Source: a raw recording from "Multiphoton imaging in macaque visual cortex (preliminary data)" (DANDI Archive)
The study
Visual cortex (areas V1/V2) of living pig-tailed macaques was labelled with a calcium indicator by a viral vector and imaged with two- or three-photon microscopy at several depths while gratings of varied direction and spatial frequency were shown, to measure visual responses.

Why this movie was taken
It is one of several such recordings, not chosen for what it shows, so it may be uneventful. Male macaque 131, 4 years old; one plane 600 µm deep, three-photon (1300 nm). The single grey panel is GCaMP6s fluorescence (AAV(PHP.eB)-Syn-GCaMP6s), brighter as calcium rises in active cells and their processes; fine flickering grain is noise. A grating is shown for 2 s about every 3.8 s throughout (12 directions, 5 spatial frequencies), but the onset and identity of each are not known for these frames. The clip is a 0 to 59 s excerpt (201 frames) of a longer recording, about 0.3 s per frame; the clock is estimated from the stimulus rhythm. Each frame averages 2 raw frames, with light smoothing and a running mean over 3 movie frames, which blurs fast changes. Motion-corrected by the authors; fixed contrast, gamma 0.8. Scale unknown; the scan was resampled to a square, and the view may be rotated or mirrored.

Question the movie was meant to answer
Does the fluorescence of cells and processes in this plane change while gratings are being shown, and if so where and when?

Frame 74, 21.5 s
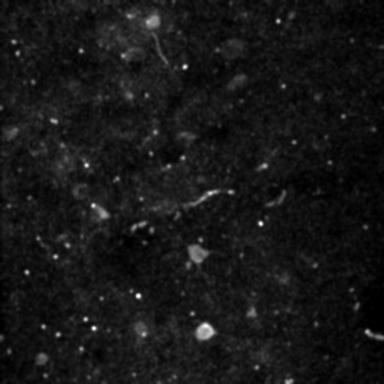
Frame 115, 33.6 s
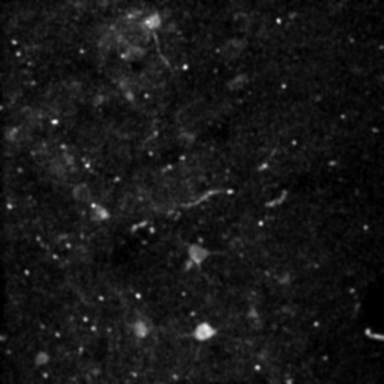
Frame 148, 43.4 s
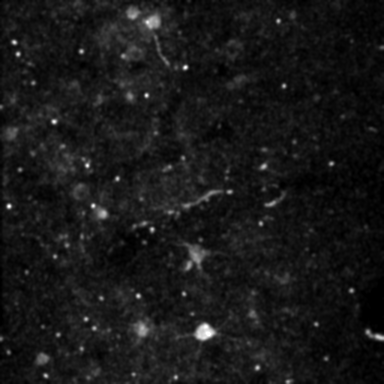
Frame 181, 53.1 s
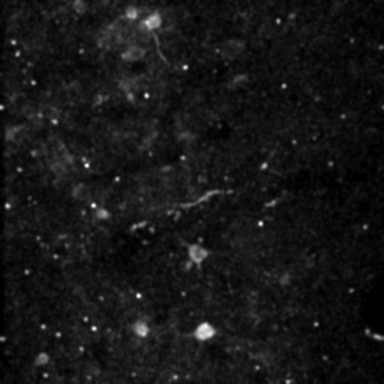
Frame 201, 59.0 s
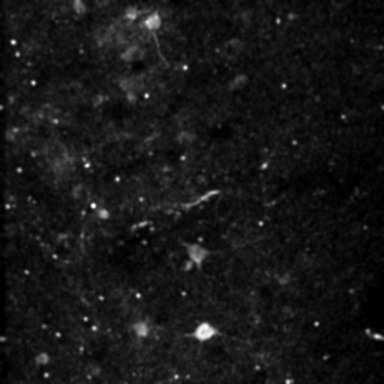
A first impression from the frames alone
One isolated strong calcium transient in about 15 gratings. Seen: barely visible at 53.7 s, at 55.5 s the cell is a bright cytoplasmic ring around a dark nucleus, it is much weaker by 57.2 s and near baseline at 59.0 s. Earlier passes through similar depths show only a faint outline. The dark nucleus suggests a healthy expression pattern, unlike the filled somata that stay bright. Established: many V1/V2 neurons are narrowly tuned, and 12 directions by 5 spatial frequencies makes an effective grating rare. Inference: a tuned response, or spontaneous firing. The loss of about half the rise in 0.5 to 0.8 s is quick for a large GCaMP6s signal, so depth motion probably sharpens the decay.

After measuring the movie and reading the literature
One neuron flares once, probably driven by a grating
A nerve cell deep in a monkey's visual cortex brightened strongly once, four- to five-fold, in a minute of striped patterns, and its smaller brightenings tend to follow the patterns' 3.8-second rhythm, so it is probably responding to them, although which pattern drove the big flash cannot be checked.

The test that would settle the cause cannot be run: the stimulus log is not aligned to the frames and no condition is seen to repeat. Tuning is therefore untested, as is the link between the big event and any one grating.

What is seen is one cell, one strong event. A large soma with a dark nucleus, 600 um deep in macaque V1/V2, rises from 79 to 392 raw units, peaks at 55.5 s and is back to baseline by 59 s. The added light is a cytoplasmic ring, and none of about 500 random discs comes close.

Could the imaging have made it? The plane oscillates in depth about every 2.9 s, but frames cutting the tissue at the same level predict only 73-95 units during the event, a five-fold excess that holds for six matching settings. Averaging of frames blurs the event to about 1.7 s wide but cannot create it. The excerpt matters more for "one in about 15": a longer stretch could hold more such events. The decay needs no help from depth motion: about 1.5 s of drive and a 0.3-0.5 s half-decay, blurred as the movie is, fits.

"Isolated" needs narrowing. Seven of 14 earlier 3.8-s cycles contain weaker rises. Leaving out the big event, the cell's best period is 3.77 s, the grating rhythm, with nothing at the depth rhythm; the noise-null p is 0.011-0.017 over all periods. Background in the same quadrant shares the phase.

Evidence against: the second half alone does not reach significance over all periods (p=0.40), 3 of 13 earlier peaks fall in the wrong half of the cycle, and seven of nine other somata lack the rhythm. The big event peaks 0.2-0.5 s before the expected phase, a match that chance gives 10-26% of the time. The whole field brightens slightly with it, and the clock was itself set from stimulus rhythm. I put visual drive at about 70% and a spontaneous or state-related burst at about 27%.

Isolated rises also occur in the other recordings, 5 of 5 by detector and 3 of 5 convincingly. The record reports no result and no source paper was found. The nearest opened paper, PMC5953536, already shows rare strong responses in macaque V1; PMC6329792 shows three-photon grating responses through mouse V1. Only the setting is left as new.

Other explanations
1. Spontaneous or state-related burst, unrelated to a grating: about 27%. For: every quadrant brightens at the same time (depth-corrected excess 9-12 raw units, about 1.6-2.3 sd; field mean z 2.0), and the event's phase alone is uninformative. Against: the cell's smaller rises favour the 3.8-s rhythm.
2. Depth motion bringing the cell into the plane: about 2%. Depth-matched frames predict 73-95, observed 392.
3. Monitor light leak: rejected for the cell, since local background is subtracted; the 3.8-s amplitude in background is 3.3 units upper right, 1.0 upper left, 0.45 in the black corner.
4. Depth motion sharpening the decay (first reader): possible but small and not needed. Matched baseline moves only 82 to 73 to 95 during the fall; kinetics fit without it.
5. Neighbour or neuropil contamination: rejected; the ring is sharp.

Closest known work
Nearest: PMC5953536 (opened, passages), awake macaque V1, GCaMP5 two-photon, layer 2: about 0.5% of cells exceed half their peak for any natural image, with narrow specificity. Same: rare strong single-cell responses. Differs: natural images, superficial, stimuli known and repeated.
PMC7738493 (opened, passages): anesthetised macaque V1, GCaMP6f two-photon, upper layer 2/3, single-cell orientation and spatial-frequency tuning. Same: grating tuning. Differs: depth, indicator, excitation.
PMC6329792 (opened, passages): awake mouse V1, 1300 nm three-photon GCaMP6s, grating responses in every layer. Same: method and indicator. Differs: species.
PMC10213453 (opened, passages): mouse, intravenous PHP.eB-Synapsin-jGCaMP7s grating responses. Same: capsid, promoter. Differs: species, sensor.
PMC8060029 (opened, passages): mouse GCaMP6s against spikes; no decay value used.
PMC8382832, PMC9588025 (not opened; listings): other macaque/monkey deep or microendoscopic imaging.
Left as new: only the setting, one cell 600 um deep in macaque cortex by three-photon; the biology is known.

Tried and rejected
First depth model (components plus linear trend) explained 31% of baseline variance and its second component rose with the event, absorbing field-wide brightening; replaced by matching on contrast-normalised static structure. Early frames (before about 5 s) sit below matched baseline (ratio about 0.5-0.7), so slow drift is not fully corrected; starting at frame 21 keeps the 3.75-3.77 s period. Field mean has no clear 3.8-s peak (R2 0.03); 20% of 1120 tiles have their best period at 3.65-3.95 s, mostly upper right; 8 of 1093 tiles away from the cell match the cell's R2. Stimulus-rhythm test in the other movies' cells showed no peak at the stated period except a weak 3.9-s one in 354 (stated 4.0 s); uncorrected motion makes this inconclusive. A first ranking of changing spots in other movies mostly returned motion flicker.

